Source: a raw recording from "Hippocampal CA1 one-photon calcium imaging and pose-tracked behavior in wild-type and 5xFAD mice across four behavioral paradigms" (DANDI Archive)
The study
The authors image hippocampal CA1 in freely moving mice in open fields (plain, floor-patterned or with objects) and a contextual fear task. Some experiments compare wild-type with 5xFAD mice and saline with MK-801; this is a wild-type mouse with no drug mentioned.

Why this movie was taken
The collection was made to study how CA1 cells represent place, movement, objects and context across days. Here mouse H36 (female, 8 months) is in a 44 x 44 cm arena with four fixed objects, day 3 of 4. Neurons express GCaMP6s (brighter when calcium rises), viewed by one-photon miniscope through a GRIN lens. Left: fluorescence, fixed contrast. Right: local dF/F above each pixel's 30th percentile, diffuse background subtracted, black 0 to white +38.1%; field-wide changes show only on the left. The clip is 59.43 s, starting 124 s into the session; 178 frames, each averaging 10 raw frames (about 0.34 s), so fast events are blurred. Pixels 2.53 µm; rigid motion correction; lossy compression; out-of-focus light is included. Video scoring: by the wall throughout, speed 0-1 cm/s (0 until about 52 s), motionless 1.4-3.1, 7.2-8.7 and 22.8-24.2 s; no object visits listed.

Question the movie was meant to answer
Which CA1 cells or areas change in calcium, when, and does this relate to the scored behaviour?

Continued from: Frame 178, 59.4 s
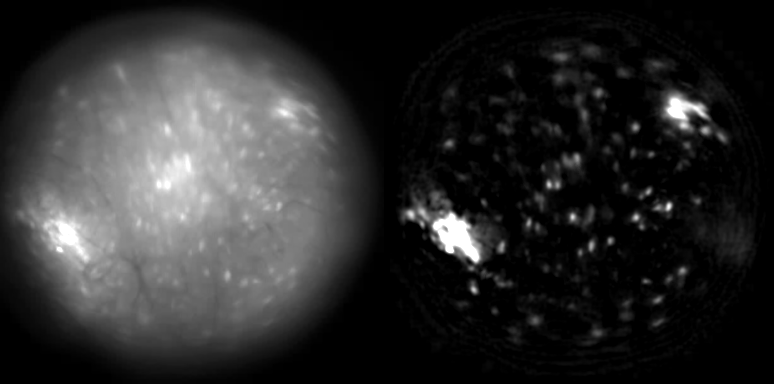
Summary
CA1 pyramidal cells admit calcium when they fire, GCaMP6s brightens, and pumps and buffers then clear it, so each glow outlasts its spikes. For about 55 s this nearly still mouse's CA1 passed activity among small, changing sets of scattered cells. Most somata rose within about a second and faded over several, while a few, such as the round upper soma (35 to 42 s), brightened repeatedly. Onsets were mostly staggered but bunched more than chance predicts, most clearly near 26.5, 28.5 and 44 s, with weaker groups near 2, 10, 20.8, 34, 38.6 and 46 s. Over this turnover, the whole field brightened by 8% (0.7 to 3.0 s), 4 to 5% (24.2 to 26.2 s), 13% (53.1 to 55.1 s) and 5% (57.8 to 58.8 s), probably diffuse neuropil and deep-cell activity, though blood flow or light level could contribute.

The pattern then changed. From about 55 s, calcium climbed in a side-margin region that reached nearly 190 µm in length, jumped inward by 58.8 s and was still growing at 59.4 s. A smaller event grew near the opposite upper margin from about 56.4 s, and a faint blurred patch rose at the facing side. Most central cells did not take part in these regional events.

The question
Partly. The movie shows clearly which cells and areas changed and when: scattered somata throughout (0.0, 18.5, 38.6 and 55.1 s), the whole field on four occasions, then two strong marginal regions (56.1 to 59.4 s). It does not establish a link to behaviour. Groups rose both inside and outside the motionless bouts; the first field-wide rise began before the 1.4 s bout, another began as the 22.8 to 24.2 s bout ended, and the cluster near 22 s preceded that bout. Turnover at zero speed rules out locomotion as its general cause. The largest field-wide rise came about a second after speed left zero, which fits movement or arousal, but only once. The regional events began about 3 s or more after movement onset and grew while mean speed was back at zero. With the mouse at one wall and no listed object visits, place and object coding are untested.

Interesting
1. The side-margin event creeps inward, jumps about 35 µm in 0.7 s and keeps growing, which could be an abnormal calcium wave of the kind described after viral, synapsin-driven GCaMP expression (PMC11265795; 200 to 300 µm across, 5 to 25 µm/s). In a day 2 clip of the same mouse, with vessels in register, the same region lit up at about 47 to 53 s and activity then appeared farther inward near 54 s, while the mouse was moving. I am confident that the event is regional and progressive and that the site recurs, but only moderately that it is a wave, since this vector used the CAG promoter. Full sessions, field-potential recording, lower indicator expression and an astrocyte-specific indicator would test this.

2. The two marginal events start over 1 s apart, during a broad field-wide rise and with some central cells also recruited. On day 2 the same two sites rose in the same order, several seconds apart. Two susceptible sites, or one site helping to trigger the other, now seem likelier than coincidence, but two clips are few. Every event across the four days would show whether the lag and order are consistent, and whether movement precedes them.

3. Scattered cells brighten nearly together during immobility. The bunching exceeds shuffled data, but ripples are only one explanation: voltage imaging in novel mazes found synchronous CA1 ensembles during immobility that were tied to theta rather than to ripples recorded on the other side of the brain (PMC12517686), and arousal shifts during stillness recruit CA1 place cells (PMC13400744). Raw-rate, source-separated traces with field recording and face or whisker video would separate these.

